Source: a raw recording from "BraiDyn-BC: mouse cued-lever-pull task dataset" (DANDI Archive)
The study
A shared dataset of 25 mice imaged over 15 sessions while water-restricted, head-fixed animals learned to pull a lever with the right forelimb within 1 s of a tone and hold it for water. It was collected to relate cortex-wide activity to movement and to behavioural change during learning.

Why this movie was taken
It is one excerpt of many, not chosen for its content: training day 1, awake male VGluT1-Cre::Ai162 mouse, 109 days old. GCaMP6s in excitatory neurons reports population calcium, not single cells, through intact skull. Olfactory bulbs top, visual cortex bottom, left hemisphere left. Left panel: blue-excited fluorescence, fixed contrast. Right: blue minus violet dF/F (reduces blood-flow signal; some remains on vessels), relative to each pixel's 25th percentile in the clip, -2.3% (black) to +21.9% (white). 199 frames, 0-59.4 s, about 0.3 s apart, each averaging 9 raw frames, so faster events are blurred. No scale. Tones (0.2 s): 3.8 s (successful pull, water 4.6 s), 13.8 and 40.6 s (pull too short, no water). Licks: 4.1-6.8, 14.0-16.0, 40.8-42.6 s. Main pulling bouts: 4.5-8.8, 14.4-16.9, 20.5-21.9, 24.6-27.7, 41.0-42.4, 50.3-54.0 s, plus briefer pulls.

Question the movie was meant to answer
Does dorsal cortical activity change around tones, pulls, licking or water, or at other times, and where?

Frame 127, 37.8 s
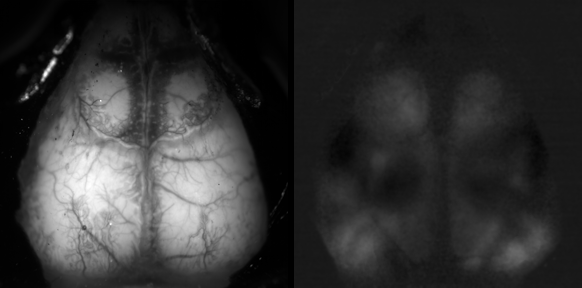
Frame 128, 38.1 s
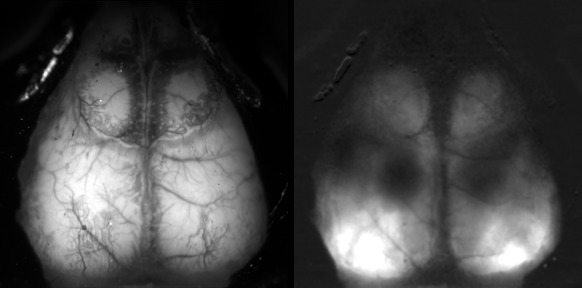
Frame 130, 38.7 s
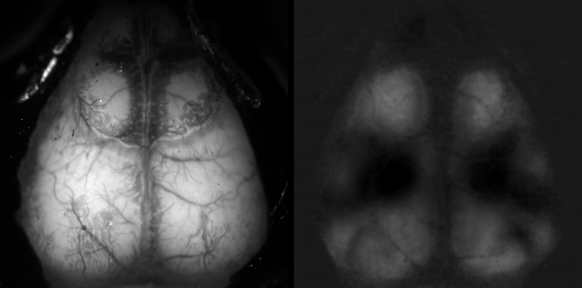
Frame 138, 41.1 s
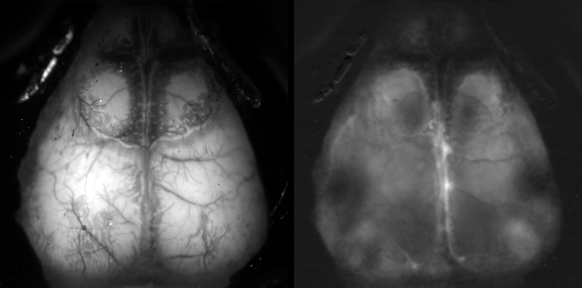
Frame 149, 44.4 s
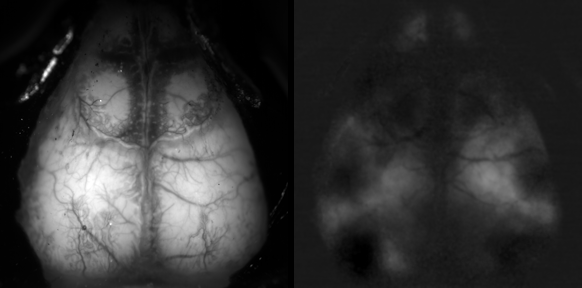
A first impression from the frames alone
The resting trough is a near negative of the movement pattern. Seen: at 39.0 s the dark trough is not just the medial pair; on each side it has a tail running to the lateral edge, just in front of visual cortex. About 5 s later (44.1 s) nearly the same medial patch and tail are bright on both sides. The notes describe the trough and the band separately but not their matching shape. Inference: the patches and tail may behave as one network (probably limb or trunk cortex plus parietal and higher sensory cortex) that is withdrawn or inhibited as a unit in stillness and recruited as a unit by whole-body movement, rather than being a passive absence of input. Residual blood-flow signal could deepen the trough.

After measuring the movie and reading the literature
One quiet-time dark map mirrors a movement map
In one quiet moment this mouse's limb-related cortex and a strip in front of visual cortex dimmed in nearly the shape that lit up five seconds later after movement, but only 2 of 8 low episodes in the clip matched this well, the two parts often change separately, and similar matches occur under anaesthesia.

The first reader saw something real in two frames. At 39.0 s a dark patch lies in medial sensorimotor cortex on each side, with a tail to the lateral edge in front of visual cortex; at 44.1 s nearly the same figure is bright. With vessels masked the maps correlate at -0.65, and 72% of the darkest fifth falls within the later brightest fifth.

The evidence against the wider claim comes next. Of 8 low episodes in the clip, 4 involve both parts and only 2 mirror the 44.1 s map below -0.5 in both corrected and blue signal. Across the 60 dimmest frames the median correlation is just -0.12. The match depends on what counts as zero: taking 18.6-20.4 s as rest leaves -0.27, or -0.08 in blue alone, although other baselines keep it between -0.41 and -0.71. The displayed zero is the clip's 25th percentile, so 'dark' means quieter than usual and cannot show inhibition.

Blood flow contributes unevenly. The left tail falls 2.3% in blue alone; the left patch falls 0.8% in blue, and violet subtraction adds the rest. Blue alone still gives -0.60. The correction deepens the patch without making the whole shape.

The single-network reading fails the reader's own test: spatial ICA separates patch from tail, and 4 of 7 high episodes are tail-only. With the global mean removed, patch and tail correlate at 0.19, against 0.92 and 0.83 between hemispheres. Global regression biases such values down, and raw coupling is substantial (0.70), but in this clip the patch follows barrel cortex (0.80) more than the tail (0.67). The simpler account is two bilateral areas with partly separate time courses, both related to body movement (0.86 and 0.57), that sometimes dip together.

It does not repeat as a stillness signature should. Matching low episodes number 0 of 4 in the same mouse on day 10 (its troughs mirror that day's own bright frames more moderately), 2 of 11 and 1 of 6 in two other awake mice, and 2 of 8 and 1 of 4 under anaesthesia. A large-scale opposing pattern independent of behaviour is therefore a serious rival. A pre-tone waiting state fits 3 of 15 tones, all in this mouse.

The source passages read do not describe this. The nearest opened paper reports mirrored co-activation patterns in mouse fMRI; what is left as new is one calcium-imaging example of modest interest.

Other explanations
1. One network inhibited or withdrawn as a unit, about 8%. For: raw patch-tail r 0.70; partial r 0.61 and 0.70 given frontal and visual signals, 0.45 and 0.52 adding barrel; PC3 gives both parts the same sign; both low in 4 of 8 main and 3 of 4 day-10 low episodes. Against: separate ICA components, 4 of 7 high episodes tail-only, global-regressed coupling near zero or negative. PC3 is 5% of variance and carries frontal cortex with opposite sign.
2. A large-scale opposing pattern not tied to behaviour (frontal up, somatomotor down), about 25%; compatible with the best explanation. For: frontal +7.8% at 39.0 s and +5 to +8% in the day-10 troughs; similar mirrors in both anaesthetised clips; global-regressed tail-frontal r is negative in all six clips, -0.27 to -0.63. Against: global regression tends to create negative correlations; anaesthetised matches were judged by template correlation, and earlier same-mouse matches came partly from frontal or visual brightness.
3. Correction or baseline artefact as the main cause of the shape, about 7%. For: violet maps mirror each other more strongly (-0.81) and violet is raised over the patch; baseline choice moves r from -0.71 to -0.27, blue to -0.08. Against: the tail is in blue alone; blue alone gives -0.60; r stays -0.65 with both violet maps regressed out; 72% overlap of the extremes. Violet lags the corrected signal by about 0.6 s, as blood flow following activity would.

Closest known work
Nearest: PMC12948315 (opened, passages): mouse fMRI shows three co-activation patterns, each with an 'anti-CAP', a mirror motif of strongly negative spatial similarity. Same: mirrored frame maps. Differs: resting fMRI and a network model; no calcium, task or movement. Left as new: one calcium-imaging example with this patch-plus-tail shape around a lever task; no new principle.
PMC7869084 (opened, passages): lightly anaesthetised mouse fMRI quasi-periodic patterns, default-mode-like/sensory areas opposite a lateral cortical network, one reversing in later frames. Fits the anaesthetised matches here. Differs: BOLD, different networks.
PMC10120783 (opened, passages): wide-field calcium in locomotion; S1 nodes most active versus rest in steady walking, and activity falls below rest on motorised stopping, most in peripheral nodes. Same modality. Differs: locomotion; the passages read do not test mirror maps.
PMC13738511 (opened, abstract only available): a rest-derived rotational mode in mouse cortex-wide calcium imaging predicts cued lever pulls. Possibly related; dataset and spatial pattern could not be checked.

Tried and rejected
One component with both signs: not found. Pure blood-flow artefact: not sufficient. Static high-variance map: r with the two frames only -0.32 and +0.39. Saturation: only frames 16, 33, 34 and 128 exceed 0.1% saturated pixels. Vertical shift: r is most negative at zero but broad, -0.57 at 12 px, so fine borders are not resolved. My first draft said other mice and anaesthetised movies lacked the match and implied troughs usually precede tones; episode and tone counts did not bear this out and both are withdrawn. 

Processing: averaging 9 raw frames blurs time but should not create a spatial mirror 5 s apart. The clip-based 25th-percentile baseline creates the minus sign and affects r. 1:1 violet subtraction deepens the patch. The excerpt is 59.4 s of a 30 min session, so counts are small. Low and high cut-offs in a check are percentile choices, and episode r is the minimum within an episode, which favours finding matches.

